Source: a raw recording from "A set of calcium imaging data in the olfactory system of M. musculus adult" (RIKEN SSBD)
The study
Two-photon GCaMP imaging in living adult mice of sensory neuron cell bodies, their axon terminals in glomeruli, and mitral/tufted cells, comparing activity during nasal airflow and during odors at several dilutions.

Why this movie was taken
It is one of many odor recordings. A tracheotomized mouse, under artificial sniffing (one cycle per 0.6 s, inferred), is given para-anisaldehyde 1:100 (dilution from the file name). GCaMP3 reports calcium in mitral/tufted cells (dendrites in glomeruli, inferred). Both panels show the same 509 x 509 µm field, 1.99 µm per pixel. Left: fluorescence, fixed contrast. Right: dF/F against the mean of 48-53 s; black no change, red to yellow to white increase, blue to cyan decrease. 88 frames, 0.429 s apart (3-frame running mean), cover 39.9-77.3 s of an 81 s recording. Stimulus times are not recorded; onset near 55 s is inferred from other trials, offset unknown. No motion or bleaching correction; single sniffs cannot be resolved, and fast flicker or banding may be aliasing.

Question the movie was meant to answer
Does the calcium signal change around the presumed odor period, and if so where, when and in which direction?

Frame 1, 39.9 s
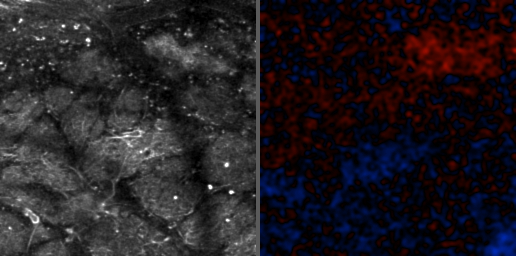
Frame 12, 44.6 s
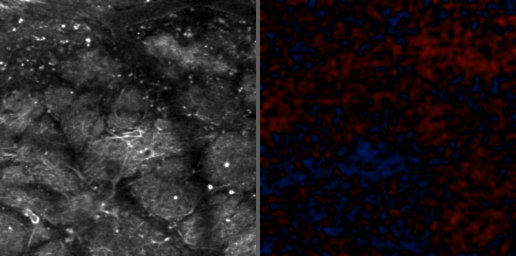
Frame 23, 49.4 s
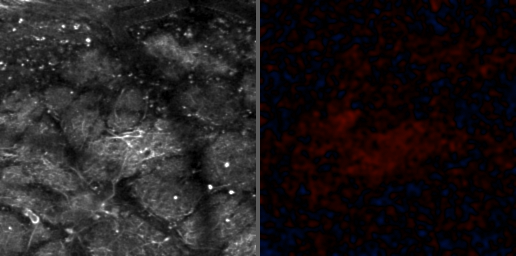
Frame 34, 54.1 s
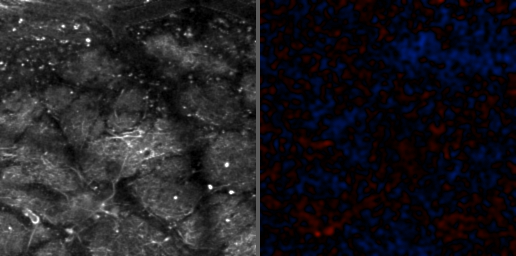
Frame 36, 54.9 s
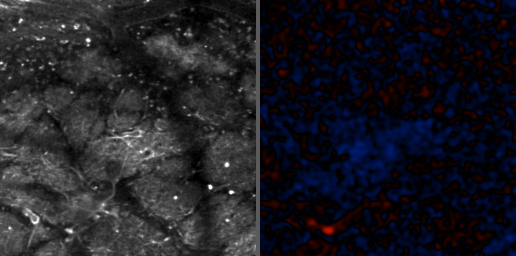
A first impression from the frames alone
A spontaneously bursting, probably tufted cell is silenced by odor and rebounds at offset. Seen: soma and process brighten together near 40.8, 47.2-47.6 and 53.7-54.9 s. The soma falls below baseline during odor although neighbouring glomeruli are strongly excited, then rises to about a third above baseline at 69.1-69.6 s and stays moderately raised later. The notes report that suppression and rebound recur in repeat trials, while burst times do not. Inference: odor converts an intrinsic or network-driven burster into an inhibited, offset-signalling cell. The quiet period could also let depolarizing conductances recover, so that the rebound is intrinsic. Offset-responsive cells are known around glomeruli, but joint bursting, suppression and rebound in one traceable cell with its process is worth following. Cell type is uncertain.

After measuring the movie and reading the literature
Odor quiets one active bulb cell, then rebound
In one mouse's olfactory bulb, one small cell that flickers at rest dropped to nearly the same low calcium level during an odor, and brightened above its resting level when the odor response ended, in 3 of 3 trials.

What cannot be tested comes first: there is no electrical recording, drug, depth stack, blank trial or second odor, so cause and cell type stay open. The count is one cell in one animal, three trials of one odor.

Within that limit the first reader's main features hold. In the main movie the cell brightens by a quarter to a third in separate events before odor. A map built only from pre-odor frames draws a thin process arcing about 150 um to the right. It follows the soma in 3 of 3 trials, and none of 126 displaced copies of the arc does as well.

When neighboring glomeruli brighten, the cell dims in 3 of 3 trials, by 19, 29 and 38%, although the tissue around it gets brighter. It ends near the same floor each time, below anything seen before odor, with less fluctuation than in every matched pre-odor window. Against a simple reading of silence, the trial-4 floor is about a tenth lower, and trial 4 is almost as steady after offset as during odor.

The cell has half recovered about half a second after the brightest glomerulus has half decayed, and peaks near 69.6 s in every trial. The overshoot is modest: 1.25, 1.16 and 1.11 times the best comparable stretch before odor. It may be partly a synchronized resumption of activity. Other patches also rise after offset, many of them after excitation, so a network effect is as plausible as an intrinsic rebound. The process repeats the rebound clearly in one trial only.

Could processing have made this? The movie is a 3-frame running mean, lightly smoothed, in one optical plane. That blurs timing and hides spike bursts, but cannot create an opposite-signed change in a compact cell. Of 195 other bright spots, none shows the dip and the rebound in all trials. The soma-width test for focus failed to give an answer, so a purely local axial shift is unlikely but not formally excluded.

Intrinsic bursting is not supported: events are few and irregular. Tufted identity is plausible but unproven. The process passes the base of the branching dendrite without climbing it, and its contrast during odor rises where it crosses excited neuropil, so it cannot be read then.

The nearest paper opened, PMC3578271, already describes continuously active juxtaglomerular neurons reduced or blocked by odor, with rebound in four of seven. What is left is a repeated single example with a traceable process, and a possible exception to the absence of off responses in external tufted cells if its identity were confirmed.

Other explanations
1. Motion or focus change, about 2%. Shift is under 0.35 px and smooth; a spot 10 px (20 um) below stays within about 5% on average; 0 of 195 other bright spots show dip plus rebound in all trials. A direct soma-width test for focus was inconclusive, because brightening neuropil entered the window.

2. Neuropil contamination, about 2%. Neuropil moves the other way during odor; subtracting it deepens the dip to -29, -38, -48%.

3. Less excitatory drive rather than GABA inhibition, about 25% as the mechanism inside the best explanation. Not separable here.

4. Intrinsic rebound versus network disinhibition or an offset drive. Undecided. 26 patches, including the soma and many that were excited during odor, are raised after offset, favoring a shared component; external tufted cells in slices rebound with bursts after hyperpolarizing steps, keeping intrinsic rebound possible.

5. Intrinsic burster. Not supported as stated: 2-4 peaks per trial, 2-7 s apart; 0.43 s frames averaged over three cannot resolve spike bursts.

6. Non-tufted juxtaglomerular cell, about 25%. The reporter line is only inferred.

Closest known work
PMC3578271 (nearest; passages opened): in vivo two-photon imaging of mouse juxtaglomerular cells. Same: continuously active cells reduced or silenced by odor with a calcium fall, rapid resumption, rebound above prestimulus rate in 4 of 7, variable in size. 12% of responding cells were INHIBITED and 3% OFF. Differs: bolus-loaded dye, 2 s pulses, mixed cell types, rebound described in spikes. Left as new: one GCaMP3 cell with about 150 um of process sharing its baseline transients, a longer response, and a nearly common absolute floor in 3 trials.

PMC4219419 (passages opened): no off responses in almost 1000 external tufted cell-odor pairs; occasional in mitral cells, rare in glomerular interneurons. This cell would be an exception only if it is an external tufted cell.

PMC6597857 (passages opened): inhalation-linked suppression in 2% of superficial tufted cell-odor responses; detection depends on baseline activity, as the trial-dependent dF/F here suggests.

PMC6620393 (passages opened): rat slices; external tufted cells burst and rebound after hyperpolarization, vasopressin tufted cells do not burst and are mainly inhibited by nerve stimulation. No odor.

PMC6397952 (abstract only): mitral/tufted ON- and OFF-like coding of odor concentration change.

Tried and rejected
Process signal during odor: contrast against flanks rises over part of the arc, opposite to the soma, but the arc crosses excited neuropil, so this was rejected as evidence for or against suppression.

Process continuing up the branching dendrite: not supported. Upward-dendrite correlation is 0.02-0.43 near its base and -0.30 to 0.15 higher; the arc bends right to about x 130-137, y 205, though its tail is weak in single trials.

A glomerulus sharing the baseline activity: none consistent across trials.

Rebound in the process: mid segments r 0.83-0.86 in trial 5, 0.53-0.68 in trial 6, 0.11-0.34 in trial 4.

Earlier comparison of detrended odor SD with raw pre-odor SD was unfair; replaced by matched windows, same direction.

Soma width and centroid for focus: inconclusive, contaminated by neuropil.

Regular rhythm: too few peaks, irregular.

